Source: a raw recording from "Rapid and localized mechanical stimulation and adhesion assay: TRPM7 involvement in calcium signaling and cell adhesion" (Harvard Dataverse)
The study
The authors vibrate the soft gel beside a cultured human umbilical vein endothelial cell (HUVEC) with a glass probe and record intracellular calcium. One series varies the gel coating; the other compares siRNA against the ion channel TRPM7 with non-targeting siRNA.

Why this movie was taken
It is one of many single-field recordings made to compare calcium between conditions, not chosen as an example. TRPM7 siRNA was given 2 days earlier; the gel is 20 kPa polyacrylamide coated with fibronectin, at 37 C. Left: DIC. Right: same field, YPet/ECFP ratio of the Cameleon calcium sensor (higher = more calcium), log colours: blue <=1.5, cyan 2.0, green 2.7, yellow 3.7, red >=5. Brightness follows sensor fluorescence; colour in dim areas is unreliable. 40x widefield, about 0.4 µm per pixel (inferred). 42 unevenly spaced frames over 967 s: 30 s apart in baseline, about 6-8 s after each stimulus, then 30 s again. Stimuli are logged in two imaging gaps: frames 6-7 (150-292 s) and 22-23 (527-656 s). The brief vibration (about 207 Hz) is not filmed; the probe is lifted before imaging resumes and its position is not logged. Channels smoothed, background-subtracted and aligned; no bleach or drift correction.

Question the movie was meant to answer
Does the calcium ratio in this TRPM7 siRNA-treated cell differ before and after each stimulus, and if so where and for how long?

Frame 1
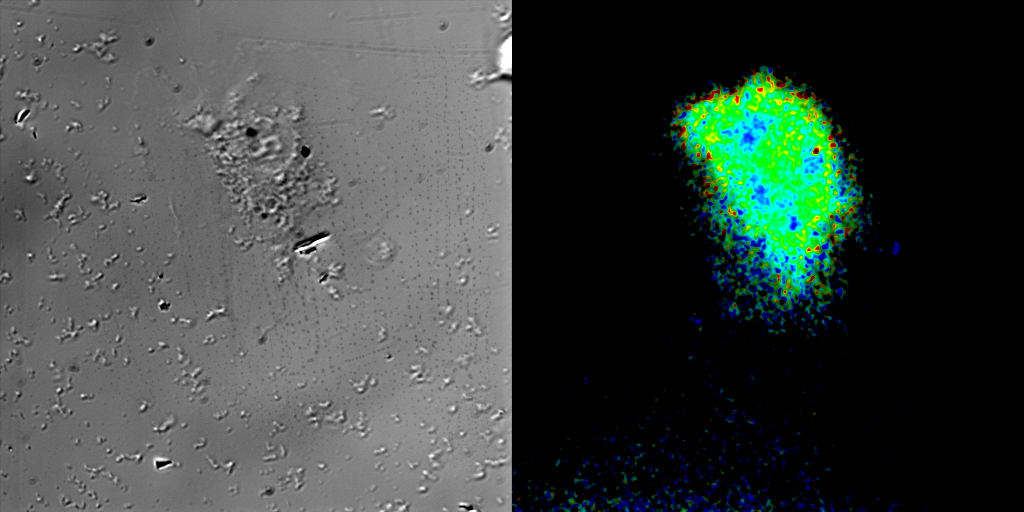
This is a single endothelial cell, spread on fibronectin that its integrins grip. Through these adhesions its actomyosin cytoskeleton pulls on the soft gel, so shaking the gel nearby should load both adhesions and membrane. Resting endothelial cells keep cytosolic calcium near 100 nM by pumping it out of the cell and into the ER. Stretch can raise it through mechanosensitive channels such as TRPM7, a calcium- and magnesium-permeable channel fused to a kinase, or by IP3-driven release from the ER. Here TRPM7 was targeted by siRNA, so the test is whether a calcium response survives; how far the protein fell in this cell is not shown.

Before any stimulus, the cell appears to be at rest: Cameleon reads about 2 to 2.7 over most of the body, with no coherent hot region or wave front, although one frame cannot exclude slow oscillation. A few patches read lower, one close to the probable nuclear region, perhaps reflecting organelles or local sensor differences rather than real calcium gradients. The extreme values along the thin margin and tapering end come where sensor is sparse, and one isolated high spot coincides with a dark particle in DIC, so neither is evidence of local calcium entry. The granular, thick centre and faint thin periphery suggest an adherent, spread cell.

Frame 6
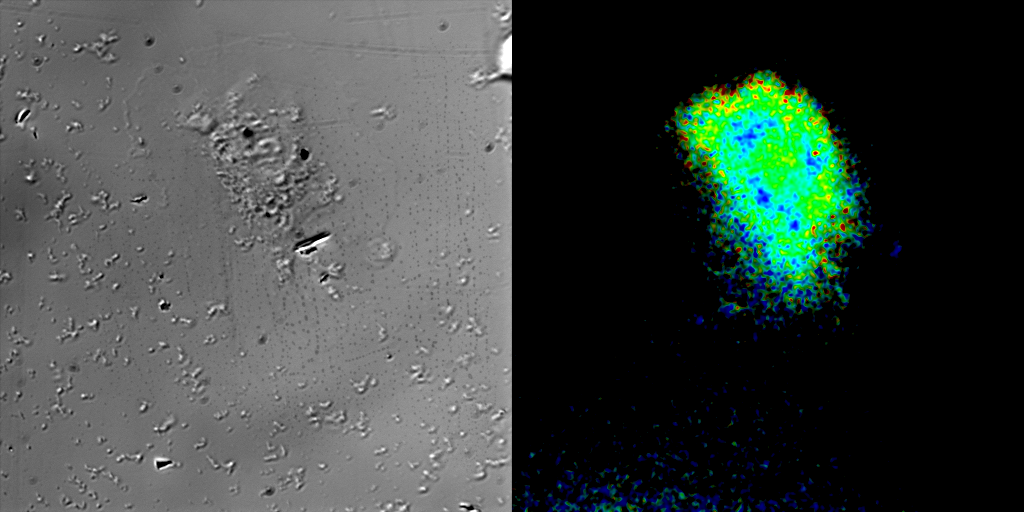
The cell holds a resting calcium level through this two-and-a-half-minute baseline: Cameleon stays at about 2.1 to 2.7 across most of the body, its typical value varying by only about 3%, with brief mottling but no sustained rise or travelling wave. Calcium leaking in from outside and from the ER is therefore probably matched by plasma-membrane pumps and SERCA. Sampling every 30 s by the imaging schedule (frame 6 falls at 150 s) argues against large, long-lasting oscillations, though a spike of a few seconds could fall between frames.

The low-ratio patches keep the same positions throughout, which strengthens the view that they mark fixed structures: free cytosolic calcium would even out by diffusion and buffering within seconds. Organelles that exclude the sensor or add autofluorescence to the ECFP channel are one possible cause. The high values along the margin flicker without spreading inward, so they still give no evidence of calcium entry. The cell shows no marked retraction or spreading, suggesting stable adhesion, and gives a steady reference for the first stimulus.

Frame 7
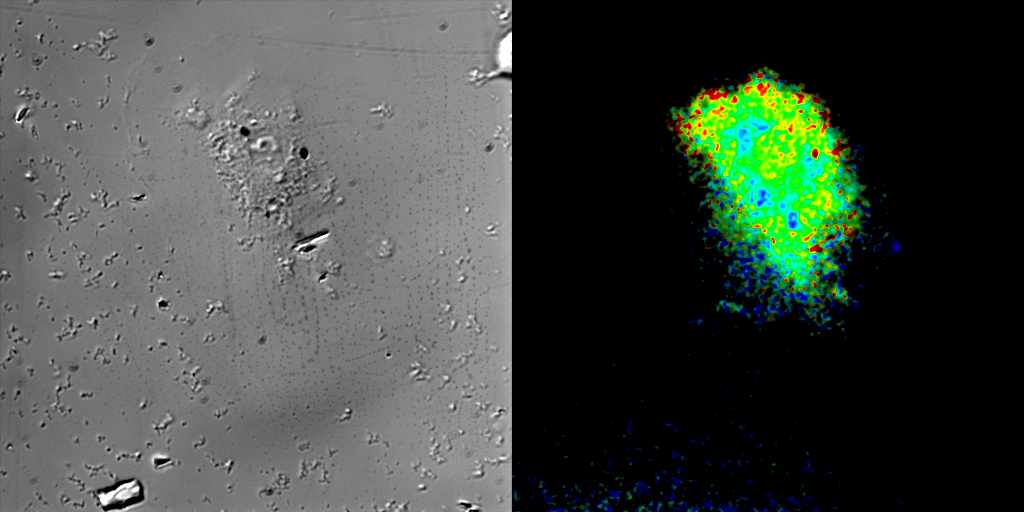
The cell's cytosolic calcium has probably risen modestly across the first stimulus. This is the first frame after the vibration gap, at about 292 s by the imaging schedule.

Cameleon climbs through the whole body, from about 2.1-2.7 to roughly 2.4-3.2, a shared increase of about 10-18% that is slightly larger at the broad end than at the taper, without one dominant hot region. The low patches keep their places but read higher in proportion, as expected if a shared cytosolic rise were added to fixed local offsets. In earlier work with this vibration device, body-wide responses in HUVECs needed calcium entry from outside, followed by PLC- and IP3-dependent ER release [PMC3203865]. The same could operate here, with entry through residual TRPM7 or another channel, but one frame taken after the stimulus cannot show where the rise began, and a larger peak may have been missed.

DIC detail looks altered, so a focus shift after probe handling could contribute. There is no visible detachment or contraction, although sensor reaches about 2-3 µm further along one flank near the taper, which focus could mimic.

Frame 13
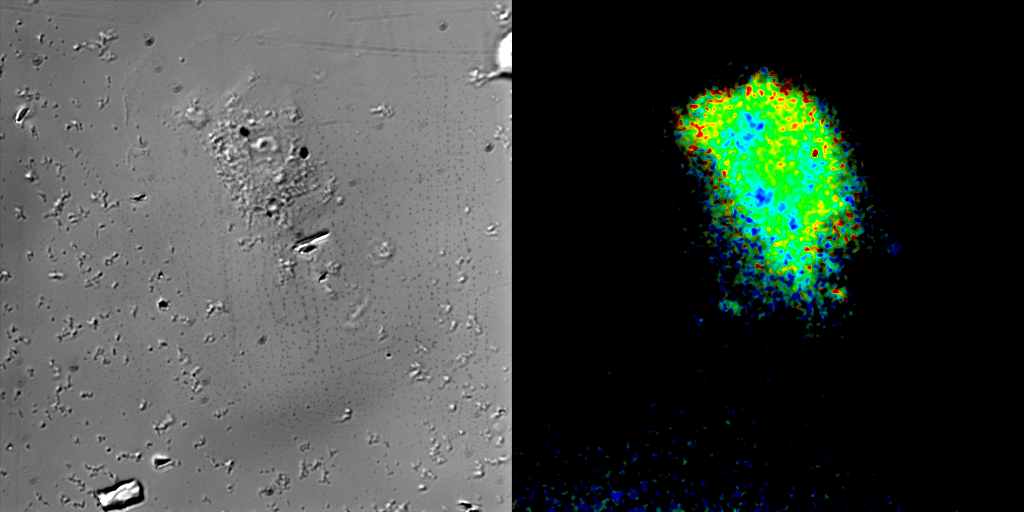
The cell is probably beginning to clear the modest calcium rise seen after the first stimulus, but only partly. Cameleon slides from about 2.4-3.2 to roughly 2.3-3.0 across most of the body, still above the resting 2.1-2.7. By the imaging schedule these seven frames span only 37 s, and about a third of the rise is lost in that time. SERCA and plasma-membrane pumps could be lowering calcium while some influx or release continues, or the rest of the offset could be optical, left over from the focus change at the gap.

The fall is shared by the whole body, without a receding front, and the fixed low patches change little. The smooth central area, probably the nucleus, also drops and stays about 8% above the body, the same excess it had at rest, which fits organelles around it causing the local offsets.

DIC detail stays steady, so defocus is unlikely to explain this decline, although faster YPet bleaching during rapid imaging could lower the ratio too. If the transient is real, some mechanical response survives TRPM7 siRNA, through residual TRPM7 or another route. The cell neither contracts nor detaches.

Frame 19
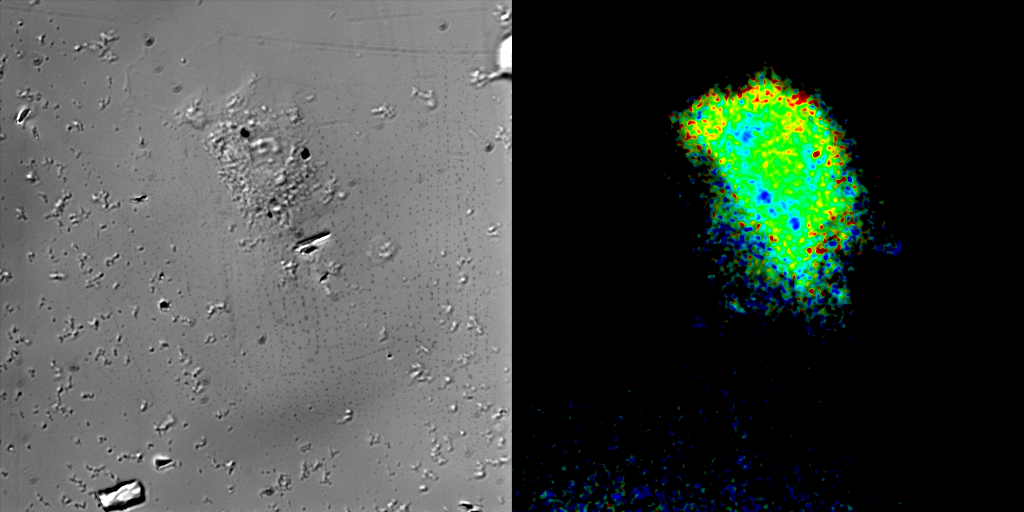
The cell stops clearing and holds its calcium at a level modestly above rest, with no second rise. Cameleon stays at roughly 2.3-3.0 across the body from about 335 to 437 s by the imaging schedule. Its typical value is still about 7-11% above the first baseline, so more than half of the rise seen just after the stimulus remains, with a slightly larger share in the broad end. Frame-to-frame mottling is as large as any drift, including the slightly higher reading at the end.

This levelling-off weakens my bleaching explanation: loss of YPet with each exposure should have kept lowering the ratio. One reading is that pumping now balances a raised influx; in other cells, store-operated entry after ER release can sustain such a plateau. The other is that the focus, which changed at the stimulus gap and has stayed changed, adds a constant offset that is not calcium. The movie cannot separate them. There are no oscillations at this sampling.

The low patches remain fixed, and the body neither contracts sharply nor detaches, so the stimulus left no visible lasting injury.

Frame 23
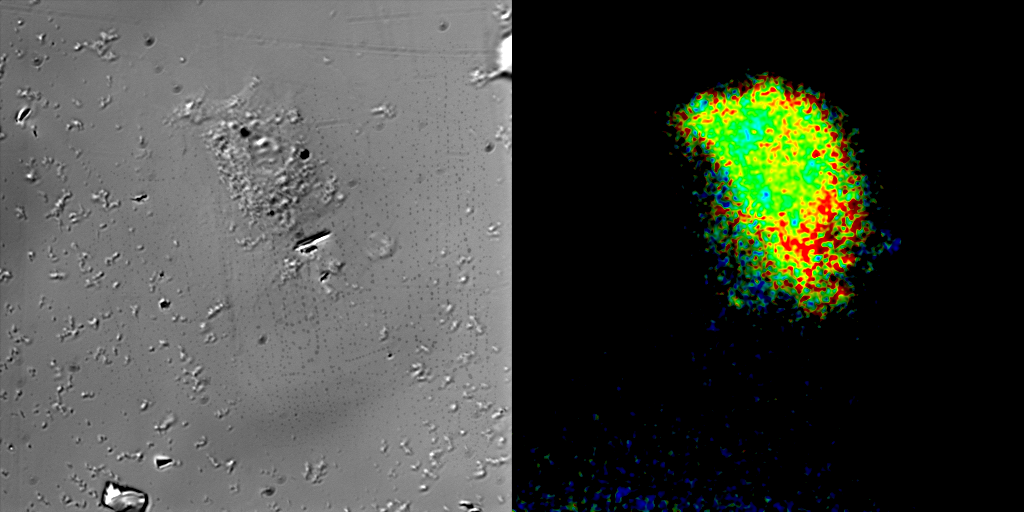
The cell has probably answered the second stimulus with a larger and clearly uneven calcium rise. By the imaging schedule this is the first frame after the second gap, at about 656 s. Through the three preceding frames Cameleon had slipped to about 2.2-2.9, so the cell was still settling and stood about 5% above its first baseline.

Now most of the body reads about 2.8-3.8, the fixed low patches fade, and the tapering end and its adjoining flank reach about 4, with many points at the top of the scale. That region read about 2.4-2.7 one frame earlier, so sparse sensor alone is unlikely to explain a rise of 50-60%, though its peak is noisy and a focus shift could contribute. The broad end rises only about 15%.

A gradient persisting seconds after vibration suggests local entry or ER release still outpacing diffusion and pumping, or a wave caught midway. In earlier work with this device, such local responses lay next to the probe [PMC3203865], so the probe was perhaps near the tapering end, but its position was not logged. Thin cytoplasm would also amplify influx through its high surface-to-volume ratio, and residual TRPM7 remains possible. The cell shows no obvious retraction.

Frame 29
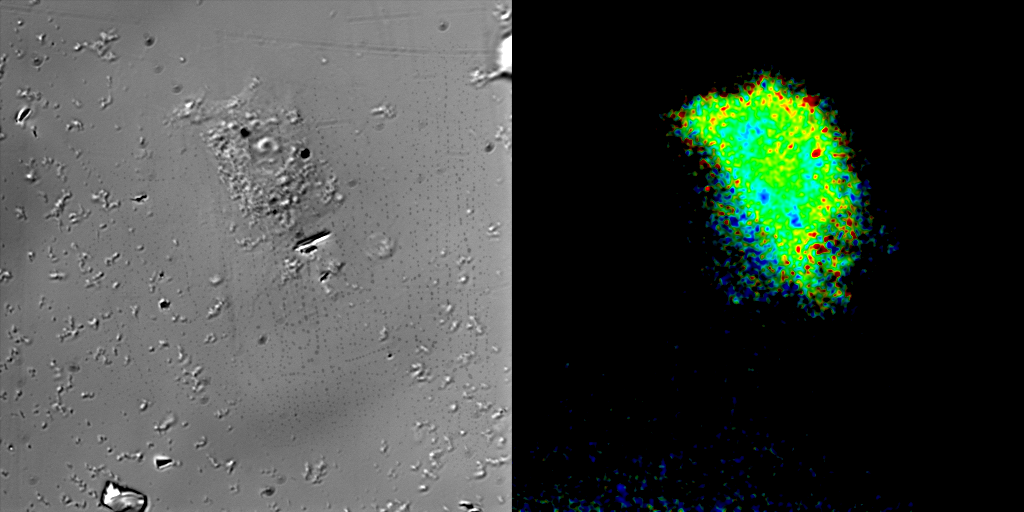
The cell is clearing the second calcium rise, fastest where it was highest. By the imaging schedule these seven frames span only 38 s. The hot tapering end and flank lose about half their excess in roughly 12 s and fall from about 4 to 2.7-2.9, shrinking in place to speckle in sensor-poor cytoplasm. Most of the body falls more slowly, from about 2.8-3.8 to 2.4-3.1, and the fixed low patches return. About three quarters of the rise is gone by the end.

No front crosses the cell, which weakens my idea of a wave caught midway. A brief local entry or ER release that has stopped fits better, with diffusion and pumping by SERCA and plasma-membrane pumps removing the excess. The broad end opposite rises slightly in the second frame, from about 3.4 to 3.5, and then falls only slowly, consistent with calcium spreading from the hot end but near the noise.

The probable nucleus follows the body, keeping the 5-10% excess it had at rest; nuclear calcium mirrors cytosolic calcium in other cells [PMC8467696], so this is probably a standing offset. DIC detail is steady through the decline, and its unevenness argues against bleaching alone. The cell neither contracts nor detaches.

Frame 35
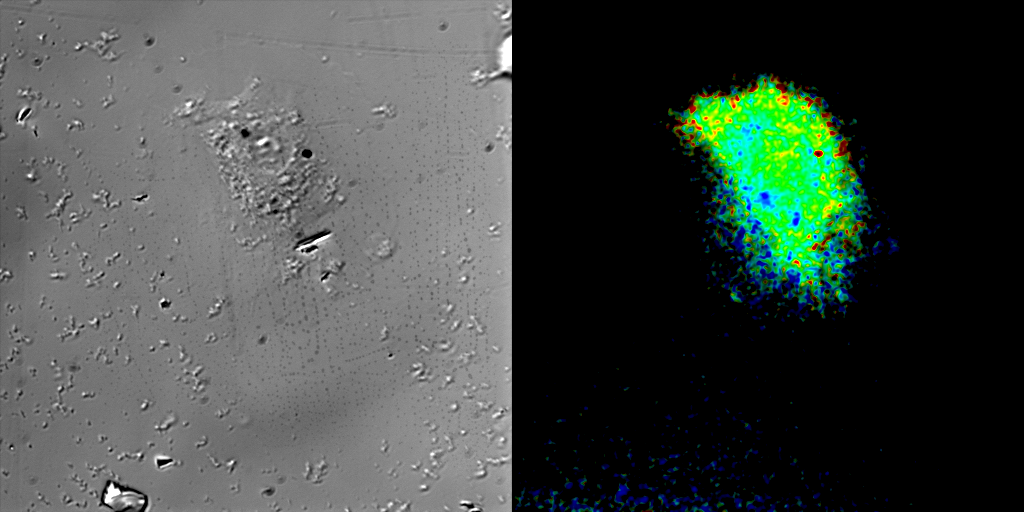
The cell has cleared most of the second calcium rise and is settling toward the level it held before that stimulus. Cameleon eases slightly over most of the body, from about 2.4-3.1 to 2.3-2.9, and much of that is within frame-to-frame mottling. By the imaging schedule this stretch covers about 700 to 757 s. Some 85% of the rise is thus gone within about 70 s of the first post-stimulus frame, a larger and faster fall than after the first stimulus. Calcium pumps work harder at higher calcium, so SERCA and plasma-membrane pumps probably sped up with the bigger load; the body still reads about 7% above the original baseline.

The tapering end, hottest just after vibration, loses most of its remaining high speckle and no longer stands out from the body, so its entry or release has not visibly persisted. That argues against a lasting membrane tear there. The margin of the broad end stays high, but its sparse sensor gave similar readings before, so it is not evidence of continuing influx.

The probable nucleus still reads above its surroundings by its usual margin, again favouring a standing local offset, and the outline holds.

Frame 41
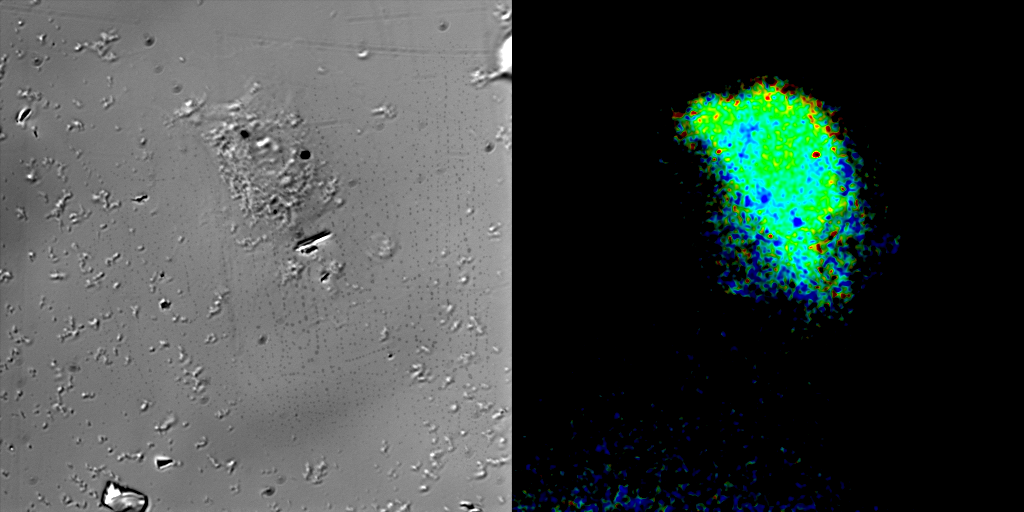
The cell completes its recovery slowly, drifting down to its resting calcium level. Across most of the body, Cameleon slips from about 2.3-2.9 to 2.1-2.7. The slope is steepest in the first 30 s but continues through the whole interval, about 757 to 937 s by the imaging schedule. The ratio passes the level held just before the second stimulus, reaches the original baseline at about 850 s, and ends some 3% below it. A gradual decline suggests pumping slightly ahead of leak until rest is regained; mild YPet bleaching or focus could explain the last small undershoot. No sustained entry or oscillations are visible at this sampling.

The broad end also falls, by about the same proportion, so its earlier high reading included a little residual calcium or shared drift as well as sparse-sensor noise. The probable nucleus keeps its small excess, supporting a standing offset.

The cell stays attached, without contraction. Both stimuli were thus followed by rises that eventually reversed, so some mechanical response probably survives TRPM7 siRNA, but without knowing the knockdown in this cell, TRPM7's share remains open.

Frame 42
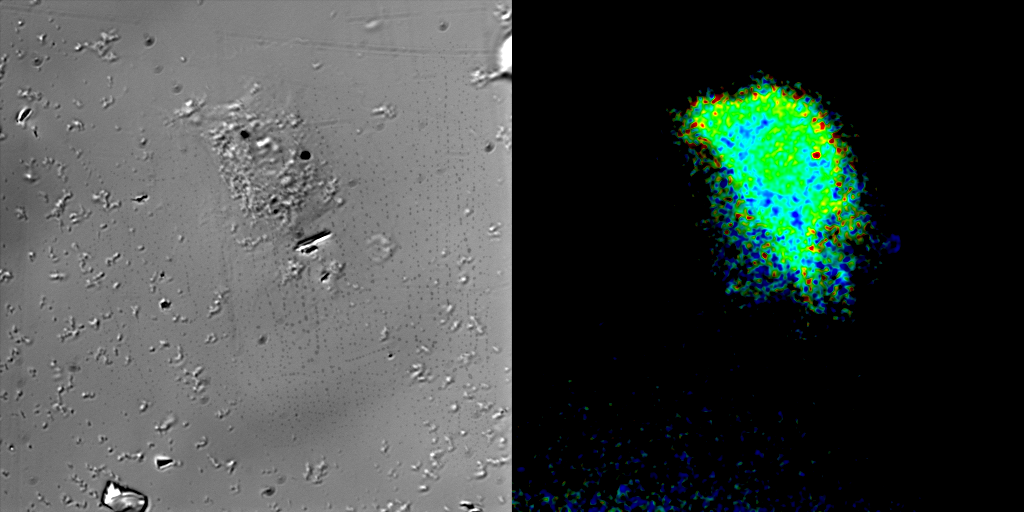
The cell stays at rest through this last interval, 30 s by the imaging schedule, with pumping still balancing leak. Cameleon remains at about 2.1-2.7 over most of the body, and no new rise or wave appears. The broad end reads as high as before or slightly higher, within its usual noise. The probable nucleus keeps its small excess, while the low patches around it persist but break up at their edges, perhaps through organelle movement or pixel noise.

Over the whole recording, the cell showed two rises: a modest, body-wide one after the first stimulus and a larger one, strongest at the tapering end and flank, after the second. The first fell by only about a third within 40 s and then lingered for minutes; the second fell by about three quarters in the same time and reached rest over the next few minutes. Meanwhile the cell's footprint crept a few micrometres, its broad end and the flank opposite the hot side drawing in while the tapering end widened. This drift was under way before any stimulus and looks like slow migration rather than a contraction. Some mechanical response therefore probably survives TRPM7 siRNA. Its source, whether residual TRPM7, other channels or ER release, cannot be told from this cell alone, and missed early peaks and focus shifts limit the measured size.

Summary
This endothelial cell pulls on the gel through integrin adhesions and actomyosin, so vibration should load its adhesions and membrane. In earlier HUVEC work with this device, entry through stretch-activated channels triggered IP3-driven ER release [PMC3203865]; SERCA and plasma-membrane pumps then restore rest. Times here follow the imaging schedule.

From 0 to 150 s, Cameleon read about 2.1-2.7 over most of the body. At about 292 s (labelled 142 s), after the first stimulus, it read about 2.4-3.2, a body-wide rise slightly larger at the broad end. About a third of this was lost within 40 s; the ratio then held 7-11% above baseline until about 437 s and was still about 5% above it at 527 s. At about 656 s (labelled 519 s), after the second stimulus, most of the body read 2.8-3.8, and the tapering end and adjoining flank reached about 4, with many points at the top of the scale. The hot region lost half its excess in about 12 s; about three quarters of the whole rise was gone within 40 s, and the original baseline was regained at about 850 s. The cell stayed attached without acute retraction. Some mechanical response therefore probably survives TRPM7 siRNA.

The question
Partly answered. The ratio differs before and after both stimuli: by about 10-18% across the body after the first (frame 7 against frames 1-6), and by about 28% overall after the second, 50-60% at the tapering end and flank but only about 15% at the broad end (frame 23 against frame 22). The first difference decayed slowly, over minutes; the second fell mostly within about 40 s and fully within about 200 s. Onset and true peak fall in the unfilmed gaps. Focus changed at both gaps and stayed changed, so the lingering part of the first difference may not be calcium, and sparse sensor makes the hot end's magnitude uncertain. TRPM7's contribution cannot be judged from this cell. In other recordings of the series, one TRPM7 siRNA cell exceeded the scale for about 40 s and another showed no clear rise, while one non-targeting cell exceeded it for about 10 s and another gave only a weak, one-ended rise. Responses thus vary widely within each treatment.

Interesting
First, the cell concentrated its second rise at one end, which cleared faster than the body. The far end rose less than a third as much as the near end, which the earlier work would class as local if the probe lay by the taper. Thin cytoplasm with brief local entry and little ER amplification is one explanation. Fairly sure of the pattern, unsure of the cause. Test: log probe position, image during vibration, and compare calcium-free medium with ER store depletion.

Second, the first rise was smaller but lingered for minutes, while the larger second one cleared quickly. Sustained entry after the first stimulus is possible, or a constant optical offset from refocusing. The second stimulus may also have been closer or better coupled. Sure of the difference in the ratio; its cause is a guess. Test: hold focus automatically, and repeat identical stimuli at one measured distance, with a sham probe approach.

Third, the cell's sensor-bearing footprint crept during the recording: the flank opposite the hot side drew in by about 4 µm and the broad end by 1-2 µm, while the tapering end widened. The widening was largely in place before the second stimulus and the retreat began in the baseline, so slow migration is likelier than a stimulus response. Focus, bleaching or sensor visibility could mimic part of it. Moderate confidence. Test: label membrane and actin, hold focus, and compare unstimulated cells.

